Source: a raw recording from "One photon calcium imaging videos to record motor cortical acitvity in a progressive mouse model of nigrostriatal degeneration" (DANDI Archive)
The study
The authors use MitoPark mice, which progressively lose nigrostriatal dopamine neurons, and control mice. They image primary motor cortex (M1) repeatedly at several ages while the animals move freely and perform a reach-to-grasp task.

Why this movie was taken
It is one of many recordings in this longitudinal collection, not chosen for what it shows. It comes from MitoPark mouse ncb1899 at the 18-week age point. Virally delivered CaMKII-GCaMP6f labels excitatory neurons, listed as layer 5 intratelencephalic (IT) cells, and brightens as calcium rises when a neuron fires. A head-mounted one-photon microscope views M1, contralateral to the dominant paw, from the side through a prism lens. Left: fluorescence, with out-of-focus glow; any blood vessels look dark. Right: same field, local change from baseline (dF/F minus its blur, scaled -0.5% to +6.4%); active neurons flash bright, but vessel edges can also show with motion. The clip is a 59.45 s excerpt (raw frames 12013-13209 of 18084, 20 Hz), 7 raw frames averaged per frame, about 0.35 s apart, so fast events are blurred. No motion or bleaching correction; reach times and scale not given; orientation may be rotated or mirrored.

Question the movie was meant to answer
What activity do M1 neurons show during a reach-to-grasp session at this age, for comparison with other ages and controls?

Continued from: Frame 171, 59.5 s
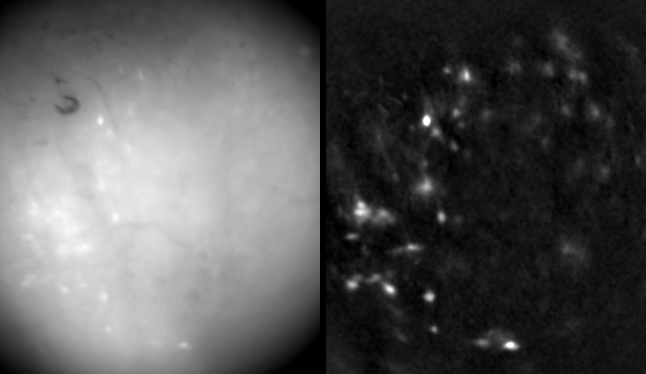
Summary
Layer 5 IT pyramidal neurons in M1 integrate cortical and thalamic input and project to cortex and striatum. Their spikes admit calcium, which brightens GCaMP6f. In this patch, activity persisted while the active neurons kept changing. Dozens of sources were active at 0.0 s, but within three seconds many had faded and neighbours had risen. A central ensemble grew by 11.2 s, stayed largely active to 16.4 s, then broke up unevenly by 19.9 s. Firing passed to the lateral cluster by 22.7 s and to an arc above the central ensemble by 29.0 s.

Activity sank to a trough at 35.0 s and, after a partial restart, to its lowest point at 40.6-41.3 s. It then rebuilt with new members. Two separate groups came on together at 51.1-52.1 s, and from about 53 s to the end at 59.5 s the patch was at its most active. Shared drive with cell-specific inputs or excitability would fit, but neither was measured.

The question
The movie answers the question partly. At 18 weeks, this MitoPark mouse still has active M1 neurons: sparse, changing groups, seconds-long activity in some cells and at most one clear burst of joint recruitment. The frames at 0.0, 19.9, 33.2, 52.1 and 59.5 s show different active sets, and spots in raw fluorescence support the strongest sources. The lull at 40.6-41.3 s and the high state after 53 s are the extremes. Most signals take about 1.4-2.4 s to halve, so a slow fade does not show that firing tapered.

Without reach times, no event can be assigned to reaching, grasping or rest. An 18-week control clip also shows sparse, changing sets with similar fading times, so turnover itself is no sign of dopamine loss, and one animal at one age cannot show one. Tissue shifts stay near half a pixel. They can mimic faint sources near dark borders, but the bright edge streaks of 32-40 s rise and fade without following them and are probably calcium signals.

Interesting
1. Separated groups switch on nearly together at 51.1-52.1 s, at about twice the average rate for this clip. Onsets over the whole clip cluster more than independent timing predicts, but this one cluster is no larger than the biggest expected by chance, and the restarts at 35.7 and 46.9 s are unremarkable. Shared thalamic or cortical drive, perhaps at movement onset, is possible. Confidence is moderate for some coordination and low for cause. Motion-correct the full-rate data, align it to paw tracking and repeat the shuffle test.

2. Two aligned processes lose signal while their somata stay bright (35.7-36.7 and 54.2-56.7 s); the second drops by more than half beside a flat soma. Dendritic calcium may clear faster, or fewer spikes may invade, as described in visual cortex layer 5 neurons [PMC6974354]. Other processes, such as one at 31-32.5 s, simply fade with their somata. Confidence is moderate for the second case and low for cause. Two-photon imaging of soma and dendrite, with somatic recording, would test this.

3. Some cells stay active for many seconds as neighbours change: an upper cell of the central rows (about 8-22 s), the isolated soma beside them (about 12-25 s) and the bottom source, which builds slowly from about 47 s and stays bright to 59.5 s. They could receive sustained input, be more excitable or be unhealthy cells with high calcium. Confidence in persistence is moderate, in cause low. Track them across sessions and controls, and record their spikes.

